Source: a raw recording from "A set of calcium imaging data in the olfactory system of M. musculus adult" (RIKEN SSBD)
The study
In vivo two-photon GCaMP imaging of the adult mouse olfactory system (sensory neurons, their axon terminals in glomeruli, and mitral/tufted cells), comparing activity during nasal airflow and during odors at several dilutions.

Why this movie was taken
It is one trial of a concentration series that includes acetophenone, guaiacol and blank trials. The mouse is tracheotomized and artificially sniffed, one cycle per 0.6 s (inferred). GCaMP3 reports calcium in mitral/tufted cells, inferred to be dendrites in glomeruli. Odor: acetophenone 1:100 (from the file label). Stimulus times were not recorded; onset at about 55 s is inferred from other sampled trials. Both panels show the same 505 x 24 µm strip (0.66 µm per pixel, enlarged 3x). Top: gray fluorescence, lightly smoothed. Bottom: dF/F against the mean of 48-53 s, 4 µm blur: black no change, red +30%, yellow +80%, white +150% or more, blue -25%, cyan -50%. 198 frames, 0.111 s apart, each the mean of 3 scans, cover 48.0-69.8 s of a 73 s recording. Motion and bleaching are not corrected, so tissue shifts can mimic signal changes; the narrow strip shows only part of any structure.

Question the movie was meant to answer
Does calcium in this strip change around odor delivery, and if so where, when and in which direction?

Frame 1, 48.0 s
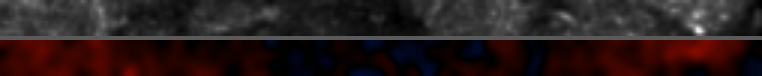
The strip crosses a layer of the olfactory bulb where mitral and tufted cells probably spread their dendritic tufts inside glomeruli. The GCaMP3-bearing processes form about four textured patches, each several tens of micrometres wide and separated by dimmer gaps, which fits neighbouring glomeruli and the tissue between them. In the bulb generally, each glomerulus collects axons from sensory neurons that share one odorant receptor. Their glutamate depolarizes the tufts, calcium enters, and local interneurons restrain or sharpen the response. Many sensory neurons also respond to airflow pressure, so sniffing alone can drive rhythmic activity. Acetophenone at 1:100 will test which glomeruli gain calcium, which lose it, and which keep following airflow.

The network is now in its pre-odor state, with artificial sniffing presumably under way. Calcium is slightly above the baseline mean, by about 8-10% (15% at most), in the glomeruli at both ends of the strip, including around a very bright compact process or small cell body, while the middle region sits near or slightly below its mean. Such unevenness could reflect the phase of the airflow-driven cycle or spontaneous firing, but tissue shift or bleaching could also produce it, and one frame cannot separate these.

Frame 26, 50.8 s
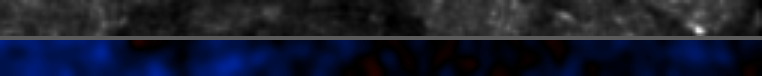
The mitral/tufted dendrites are still in their pre-odor state, and airflow-driven input is pacing them: their calcium rises and falls once per 0.6 s sniff, with no lasting change. The glomerulus at the end opposite the bright compact structure shows this best, swinging about 7-9% either side of its mean. It peaks at 48.0, 48.7, 49.2, 49.9 and 50.4 s and reaches its troughs in between, the latest at 50.8 s.

The other textured glomeruli follow the same rhythm more weakly, by about 3-5%, and those in the half bearing the bright compact structure peak about 0.04 s later. The dim tissue between them barely swings, so the rhythm belongs to the tufts rather than to the whole field. Processes stay in place to within about 0.1 µm along the strip, which argues against sideways movement, though small movement in depth could still contribute. Odor responses will need to outlast or exceed these swings.

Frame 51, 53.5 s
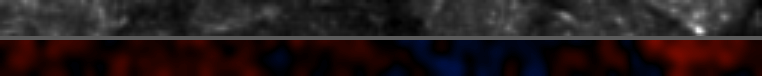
The mitral/tufted dendrites are still cycling around their pre-odor calcium level, one swing per sniff, with no lasting odor response. In the glomerulus at the end away from the bright compact structure, calcium recovers from its 50.8 s low and peaks at 51.1, 51.7, 52.3, 52.9 and 53.5 s, each time about 5-7% above its mean, with troughs of 6-9% below at 51.3-51.4, 52.0, 52.5 and 53.2 s. Five cycles of constant timing and size make airflow-paced input the likeliest cause.

The glomeruli do not move quite together. At 53.5 s dendrites around the bright compact structure reach about 8-10% above baseline while the glomerulus nearer the middle stays about 3% low, missing part of its upswing. Different receptor inputs or local inhibition could give glomeruli this independence, and a small depth shift could contribute. The local rise stays within the swings these dendrites have already shown and precedes the inferred odor onset, so it is not a response.

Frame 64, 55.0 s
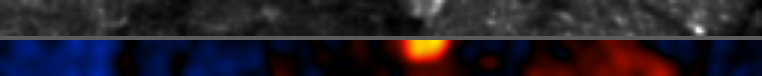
A compact group of mitral/tufted processes has suddenly gained calcium at the edge of the glomerulus nearer the middle, where it borders dim tissue. Up to 54.9 s this spot only flickered within a few percent of baseline, but by 55.0 s it is roughly 65-85% above it, many times larger than the ongoing swings. The fluorescence itself brightens across about 20 µm while neighbouring processes hold position, so a tissue shift is unlikely. A burst of spikes or strong synaptic input probably opened calcium channels there. Because the strip cuts the structure off, it could be a tufted cell body or the margin of an active glomerulus.

It may not be alone. Dendrites on the side of this textured region facing the bright compact structure stand about 8-15% above baseline at a moment when their sniff cycle should be at its trough, so they too are probably starting to be driven. That makes acetophenone's arrival likelier than an isolated spontaneous burst. The far-end glomerulus is about 10% low, as its cycle predicts, and the rise around the bright compact structure at 53.5 s had gone by 53.8 s, so it was a passing swing.

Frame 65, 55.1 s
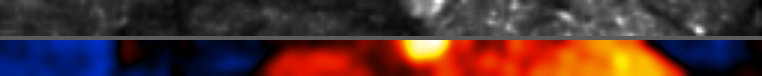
Acetophenone has probably now reached the bulb's circuit, because mitral/tufted dendrites across the middle of the strip gain calcium together within about 0.1 s. The glomerulus nearer the middle goes from near baseline to roughly 30-70% above it, most strongly on the side facing the bright compact structure, where the rise was already starting at 55.0 s. The dendrites across the dim gap rise by about 30%, and the compact group that led at 55.0 s now exceeds 100%. This recruitment makes an isolated spontaneous burst less likely. Shared receptor input probably releases glutamate across each glomerulus at once, and coupling among sister tufts could help synchronize them.

The rise stops at a sharp border: dendrites around the bright compact structure sit about 7% below baseline. Such selectivity, with processes still in place, argues against tissue movement. The far-end glomerulus goes down instead, to about 13% below its mean, lower than any pre-odor trough and at a phase when its calcium should already be recovering. Suppression there may therefore be starting as the other glomeruli are excited, by fast inhibition between glomeruli or reduced sensory input, though one moment cannot settle it.

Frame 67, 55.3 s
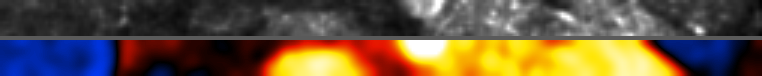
The mitral/tufted dendrites of two glomeruli are now strongly driven, with most of the calcium entering in about 0.1 s. By 55.2 s the glomerulus nearer the middle climbs to roughly 60-100% above baseline, and the core of the one across the dim gap triples its rise, to about 90%. Both gain less by 55.3 s, reaching about 70-120%, while the compact group reaches the display limit of 150%. A synchronous volley of sensory input, probably amplified by spiking, would explain the steep phase. The slowing could mean the input is easing or inhibition is arriving, but GCaMP3's own kinetics blur that timing.

The dim gap rises only to about 20-30%, perhaps from sparse processes or out-of-focus light, so the two glomeruli remain distinct units. The far-end glomerulus is about 16% low and dendrites around the bright compact structure about 9% low, just when the sniff cycle should have lifted both to about 6% above their means. Both have lost an upswing, which a trough of the cycle cannot explain, so suppression has probably begun within about 0.2 s of the excitation. Inhibition from the active glomeruli or reduced sensory firing could cause it.

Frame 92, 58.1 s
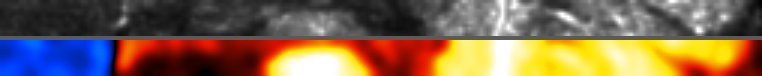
Acetophenone-driven activity now splits into sustained, delayed, transient and suppressed components, and the excited ones are paced by the sniff. Dendrites in the first two glomeruli stay highly active for nearly 3 s, and those in the larger one pulse by 30-40% at 55.8, 56.4, 57.0, 57.6 and 58.2 s, so each sniff delivers a fresh volley. These peaks fall about 0.1-0.15 s earlier in the cycle than before odor, as stronger drive would produce. One thin process crossing the larger glomerulus outshines its surroundings by 55.7 s and stays near the display limit, as an active mitral/tufted cell's primary dendrite might.

Dendrites around the bright compact structure fall to 13% low, then climb in steps from the second odor sniff, with peaks of 26, 48, 63 and 72% by 57.6 s. Weaker receptor affinity or release from early inhibition could delay them. Dendrites between the far-end and smaller glomeruli also rise late, by about 15-25%, but a blank trial shows a similar rise, so acetophenone may not cause it.

The compact group, rounded like a cell body, fades after 56.2 s to roughly 25-30%, suggesting adaptation or inhibition of that cell. The far-end glomerulus stays 20-24% low and its sniff rhythm shrinks from about 7% to under 1%. Loss of level and rhythm together favours true suppression, by inhibition or reduced sensory input, over movement.

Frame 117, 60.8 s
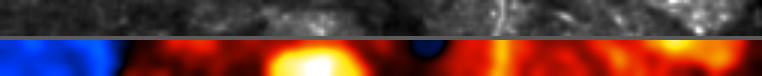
The bulb's odor response is now splitting by glomerulus: the larger one is disengaging while its smaller neighbour across the dim gap stays highly active. The larger glomerulus still pulses with every sniff, but each pulse is weaker, beside the thin process peaking at about 112% at 58.2 s, then 91, 81, 67 and 53% by 60.5 s, with the floor between pulses sinking from about 60% to 27%. This is a gradual decline riding on the sniff rhythm. The thin process declines too, from the display limit to about 60-65%, so the putative primary dendrite is probably less active. The smaller glomerulus's core stays near 140-150%, and dendrites around the bright compact structure keep pulsing to about 71-76% with almost no decline. Receptor adaptation, adaptation within the bulb (known in mice, PMC8474650) or local inhibition could weaken the larger glomerulus first; clearing acetophenone alone should weaken the dendrites around the bright structure as well.

The compact group's site passes baseline near 59.5 s and is about 5% below it by 60.8 s, which favours inhibition or adaptation of that cell over simple fading, though lost background glow could contribute. The far-end glomerulus remains 23-25% low and almost without sniff rhythm, strengthening the case for sustained suppression.

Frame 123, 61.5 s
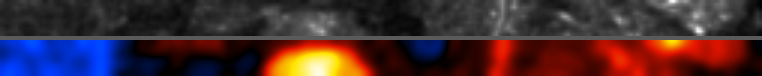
The excited dendrites give one more brief rise, then lose calcium together, so acetophenone's drive is probably weakening across the circuit. After a small dip at 60.9 s, the larger glomerulus, its thin process and the dendrites around the bright compact structure climb slightly by 61.1-61.2 s, as one more sniff's input could cause. All three then fall over about 0.3 s while holding position. At the same phase of a 0.6 s cycle, the larger glomerulus is lower at 61.5 s (about 5-15%) than at 60.9 s (about 25-30%), so this exceeds the sniff swing. The thin process drops to about 30%, and most dendrites around the compact structure to 20-40%. GCaMP3's slow decay means firing may have dropped faster.

The smaller glomerulus only slips from the display limit to about 120-140% at its core, perhaps because its receptor input is stronger. The far-end glomerulus stays about 20-25% low despite the waning excitation, so its suppression does not simply track the larger glomerulus's activity.

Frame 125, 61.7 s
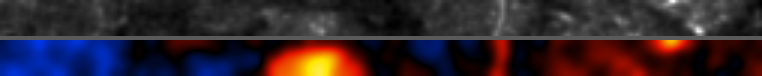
Acetophenone's excitation is ending in most of the strip, and the mitral/tufted dendrites are returning to their pre-odor calcium level, probably as spiking stops and calcium is pumped out. The larger glomerulus is back near baseline, with patches slightly below it beside the compact group's site. Dendrites around the bright compact structure fall from about 20-40% to 0-15%, and those on its outer side lose nearly all their rise within 0.2 s.

Two processes lag behind their neighbours: the thin process still holds about 20-30%, and a small spot near the bright compact structure about 60-70%. Single cells may therefore keep firing, or clear calcium more slowly, after the surrounding tufts quiet. The smaller glomerulus now clearly joins the decline, its core dropping to about 90-100%, which points to weakening odor input overall.

The far-end glomerulus eases slightly, to about 15-20% low. That could be the start of release from inhibition, but is no larger than a sniff-cycle swing.

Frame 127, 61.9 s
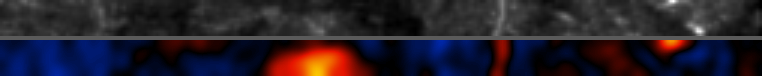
The mitral/tufted dendrites continue to shut down after the odor response, and the larger glomerulus now slips slightly past baseline, to about 5% below it around its still-raised thin process. Inhibition outlasting excitation or adaptation of the sensory input could produce this, but a small depth shift could too. The dendrites around the bright compact structure settle into a mix of slightly raised and slightly low patches, so most of their excitation is over.

The smaller glomerulus still declines steadily, its core dropping to about 65-70% while its margins shrink, as expected if input has weakened and calcium is being cleared. The thin process and the small bright spot fade more slowly, at about 13% and 55%.

The far-end glomerulus recovers from about 20% low at 61.6 s to about 9% low by 61.8 s, then holds. This is its first clear upswing since the odor began, of a size it had not shown for about 6 s, and it peaks at the same sniff phase as before odor. Airflow drive is probably returning there as suppression begins to lift.

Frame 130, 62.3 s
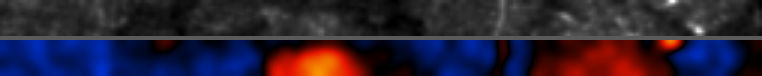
The mitral/tufted dendrites between the thin process and the bright compact structure briefly regain calcium while most of the strip stays quiet. They hover near baseline until 62.1 s, begin to rise at 62.2 s, and by 62.3 s are roughly 15% raised, up to about 20%, over nearly 90 µm. Dendrites just beyond the bright compact structure stay about 10-15% low, so the two sides are probably separate glomeruli or functional zones. A fresh sniff carrying residual acetophenone, or airflow alone, could drive this. It slightly exceeds their pre-odor swings of up to 10% and comes earlier in the sniff cycle than their pre-odor peaks did, so their drive has not simply returned to its former state. A small depth shift remains possible but would not single out one glomerulus.

The smaller glomerulus's core falls to about 55% by 62.2 s, then pauses, while the thin process nears baseline, consistent with reduced activity and calcium clearance. The larger glomerulus stays about 10% low. The far-end glomerulus drops back to about 16% low at 62.2 s, supporting continued suppression beneath its earlier upswing.

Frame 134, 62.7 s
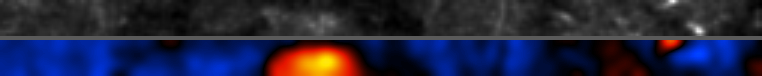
The smaller glomerulus is being driven again rather than simply clearing calcium: its core climbs from about 55% to roughly 70-75% above baseline by 62.6-62.7 s. Pumps alone cannot raise calcium, so its dendrites probably received another volley, perhaps from residual acetophenone carried by a sniff or from after-discharge. A small depth shift could add to the rise, but its neighbours do not brighten with it.

The dendrites between the thin process and the bright compact structure do the opposite, falling from about 15% to baseline. Their rise therefore lasted only about 0.4 s, which fits one sniff-paced swing rather than a second odor response. The thin process does not stop at baseline but passes to about 9% below it, joining the after-low of the glomerulus around it, while the small bright spot still holds about 40%.

The far-end glomerulus returns almost to baseline at 62.5 s, then drops to about 15% low by 62.7 s. That peak comes 0.6 s after its 61.9 s upswing, as airflow pacing over lingering suppression would predict.

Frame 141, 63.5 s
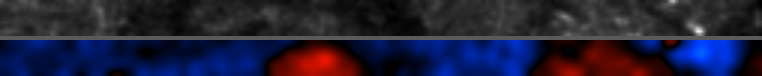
The mitral/tufted dendrites are settling back into airflow-paced cycling, now over uneven after-effects of the odor. Between the thin process and the bright compact structure, calcium rises to about 11% by 62.9 s, falls just below baseline by 63.3 s and returns to about 8% by 63.5 s; with the rise at 62.3-62.4 s, these peaks lie 0.6 s apart, one per sniff. The far-end glomerulus swings at the same pace about 0.14 s later, reaching 3% low at 63.0 s and baseline at 63.6 s between lows of 14-16%. Before odor these two groups peaked almost together, so the odor has left the first group firing earlier in the sniff. Changed receptor input or inhibition could cause such a shift; movement in depth should not.

The smaller glomerulus resumes its decline, its core dropping to about 25-35%, so the 62.7 s rebound was brief and its drive is fading. The small bright spot falls to about 10%.

Dendrites immediately around the bright compact structure sink to about 20-28% low and almost stop cycling. Lasting inhibition or adapted sensory input could remove both their resting calcium and their airflow drive, which a local depth shift alone explains less well.

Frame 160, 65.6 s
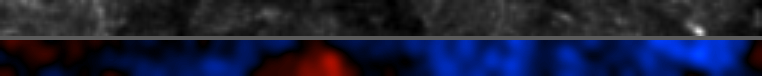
The excitation left by acetophenone is nearly gone, and the previously driven dendrites now sit mostly below their pre-odor calcium level while the far-end glomerulus recovers. That glomerulus swings between about 11% low and 2-5% above baseline, peaking at 64.3, 64.8 and 65.5 s, so its suppression is probably lifting, with sniff-paced input showing through.

Between the thin process and the bright compact structure, calcium still peaks once per sniff, but peaks shrink from about 8% to just below baseline and troughs reach 9% low by 65.6 s. These dendrites now peak about 0.2 s ahead of the far-end glomerulus, a wider gap than at 63 s, so the two groups are drifting out of step.

The larger glomerulus stays 12-14% low with no measurable sniff rhythm, and tissue around the bright compact structure about 20% low, its small spot having faded by 63.8 s. Bleaching should not spare the recovering far-end, and sideways movement stays within about 0.5 µm, so lasting inhibition or adapted sensory input is likelier, with some depth drift still possible. Mitral-cell after-hyperpolarization lasts for hundreds of milliseconds in slices (PMC4463813), too short to explain it alone. The smaller glomerulus's core eases slowly to about 15-25%, suggesting residual activity.

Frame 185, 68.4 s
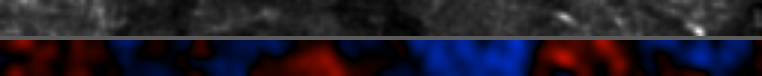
The far-end glomerulus has come out of suppression and is back to airflow-paced cycling of its pre-odor size. Its dendrites peak about 6-10% above baseline at 66.1, 66.7, 67.3, 67.8 and 68.5 s and fall about 5-8% low in between. Folded on a 0.6 s sniff, these highs and lows fall at the same phases as before odor, so the odor damped this rhythm without resetting it.

Between the thin process and the bright compact structure, calcium peaks grow sniff by sniff, from near baseline at 66.5 s to about 5% at 67.0, 11% at 67.6 and 20% at 68.1 s, before easing to 9% at 68.4 s. The last exceeds every pre-odor swing, so recovering airflow drive or rebound from inhibition fits. Each peak also comes a little earlier in the sniff, 0.2-0.3 s ahead of the far-end, and the two groups now work nearly in opposition. Around the bright compact structure, dendrites ease from about 20% low to roughly 9%, mostly after 68.3 s.

The larger glomerulus remains about 12% low and without rhythm, so its inhibition or adaptation lasts longer. Its neighbours' recovery makes bleaching an unlikely shared cause of the after-lows. The smaller glomerulus's core holds a 10-15% residue.

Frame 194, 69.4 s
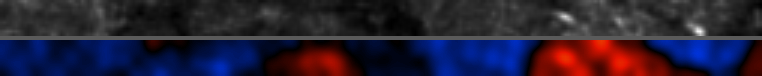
The mitral/tufted network is now firmly paced by airflow again, with two groups of dendrites working in near-opposite phase. The far-end glomerulus is about 6-8% above baseline at 68.5 and 69.0 s and 6-8% low at 68.8 and 69.4 s. The dendrites between the thin process and the bright compact structure are weakest at 68.5 and 69.0 s (about 2-5%) and peak at 68.7-68.8 and 69.4 s. Before odor the two groups rose almost together, so this opposition is new. Rebounding drive in one group, or inhibition between glomeruli, could have shifted its timing; sniff-locked movement is a poor explanation, since it should have kept the old phase.

Those peaks reach about 20%, locally 30%, twice the pre-odor swings, so rebound excitation or stronger airflow drive becomes more plausible. The smaller glomerulus pulses weakly in step, so its residue probably includes sniff-driven input.

Dendrites around the bright compact structure cycle weakly between about 4 and 15% low, reaching their lows at 68.8 and 69.4 s, so part of their recovery was sniff phase. The larger glomerulus stays about 12% low with no rhythm, as lasting inhibition or lost sensory drive would predict.

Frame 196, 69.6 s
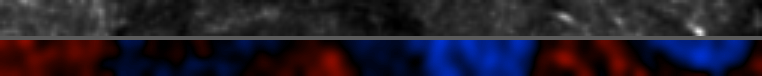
The mitral/tufted dendrites complete another half-turn of the sniff cycle, and the two opposed groups trade places. The far-end glomerulus gains calcium, from about 8% low at 69.4 s through near baseline at 69.5 s to roughly 8% raised, as the dendrites between the thin process and the bright compact structure fall from about 22% to 7%. Both states match those at 69.0 s, one 0.6 s cycle earlier, so airflow-paced input reaching them at different phases remains the likeliest cause. GCaMP3's reported decay constant of about 150 ms (PMC4429559) allows a fall of two thirds in 0.2 s once calcium drops, so movement is not needed to explain its speed.

The smaller glomerulus slips with the falling group but keeps about 10%. The larger glomerulus and the dendrites around the bright compact structure stay about 12-13% low through this reversal. Airflow pacing has therefore returned in part of the strip, while lasting inhibition or adapted sensory input, perhaps with some drift, still holds the rest below its pre-odor level more than 14 s after the inferred onset.

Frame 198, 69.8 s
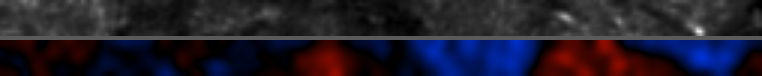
The mitral/tufted network is turning through the sniff cycle again as the record ends. The far-end glomerulus holds about 7% above baseline at 69.7 s, then drops to near baseline by 69.8 s. The dendrites between the thin process and the bright compact structure bottom out near 4% at 69.7 s and recover to about 10%. This renewed opposition fits airflow input acting at different phases of the sniff in the two groups.

The smaller glomerulus's core stays at about 10-12% through this turn, so it probably holds a slow residue of activity besides its weak pulsing. The larger glomerulus remains about 12% low. Dendrites around the bright compact structure ease slightly at 69.7 s, then sink again, suggesting a weak rhythm over their after-low.

Acetophenone thus probably drove excitation with different latencies and durations, and suppressed the far-end glomerulus together with its sniff rhythm. Airflow pacing has returned there and, shifted in phase, beside the bright compact structure. The remaining lows have lost or weakened their airflow rhythm, which favours inhibition or adaptation over drift, though a single plane cannot exclude some depth change.

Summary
Mitral/tufted dendrites collect sensory-neuron input within glomeruli, while local interneurons shape how strongly and how long they respond. Before odor (48.0-54.9 s), their calcium swung by less than about 10% once per 0.6 s sniff, so airflow was probably pacing them. At 55.0 s a compact group, possibly a cell body, rose first. By 55.3 s two glomeruli stood about 70-120% above baseline, probably after a synchronous sensory volley, and then pulsed with every sniff. Dendrites around the bright compact structure dipped, then joined in steps from the second odor sniff, reaching about 72% by 57.6 s. The far-end glomerulus fell 20-25% and almost lost its sniff rhythm. The larger glomerulus weakened pulse by pulse from about 57 s and reached baseline by 61.7 s. The smaller one stayed near the display limit until about 61 s, rebounded briefly at 62.7 s and kept a residue. The far-end rhythm returned from 61.8 s. The larger glomerulus and dendrites around the bright structure stayed about 10-20% low with little or no rhythm, probably through lasting inhibition or adapted sensory input. From about 64 s two groups drifted into opposite phase, which lasted to 69.8 s.

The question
Yes: calcium changes in this strip around the inferred odor delivery, in both directions. Large rises begin at 55.0-55.1 s, dominate the two middle glomeruli by 55.3 s, and mostly end by 61.7 s. The far-end glomerulus goes the other way: it drops below its sniff cycle at 55.1 s, is about 20-25% low from 55.5 to 61.6 s, and cycles around its pre-odor level again by about 65-66 s. Both the rises and this suppression recur in trials at 1:2700 and 1:8100, and neither appears in the blank trial, so acetophenone is the likely cause and movement a poor one. Two smaller changes are less secure. The late 15-25% rise between the far-end and smaller glomeruli also occurs in the blank. Dendrites around the bright structure fall 10-15% at the weaker dilutions and more gradually in the blank, so only their large rise at 1:100 points to strong acetophenone. After-lows in the weaker trials follow glomeruli that had been excited, which argues against bleaching or general drift, but their cause is not shown. Unrecorded stimulus times and one trial per dilution limit the answer.

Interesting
1. Dendrites on the two sides of the thin process rise together at 55.1-55.3 s but later separate at a sharp border: by 69.8 s one side is about 12% low with no sniff rhythm, while the other cycles above baseline. They probably belong to two glomeruli that share odor sensitivity but differ in how fast inhibition or adaptation of their input recovers. Moderately sure; map receptor-labelled axons, image axon terminals and dendrites together, and repeat trials.

2. The compact group leads at 55.0 s, fades after 56.2 s while neighbours stay active, and is slightly below baseline by about 60 s. It also leads and fades early at 1:2700 and 1:8100, so the behaviour belongs to this cell or cluster. A tufted cell with early firing, then adaptation or inhibition, could do this. Identity is uncertain; record its spikes during volume imaging, with and without GABA-receptor blockers.

3. Far-end dendrites and those beside the bright compact structure peak within about 0.04 s of each other before odor but nearly 0.3 s apart, half a sniff, by 68.4-69.8 s. The far-end keeps its old phase, so the other group has shifted, perhaps through rebound drive or altered inhibition. The shift is clear in this trial but its cause is unknown. Vary sniff rate, stop airflow, block inhibition locally, and add a calcium-insensitive fluorophore.

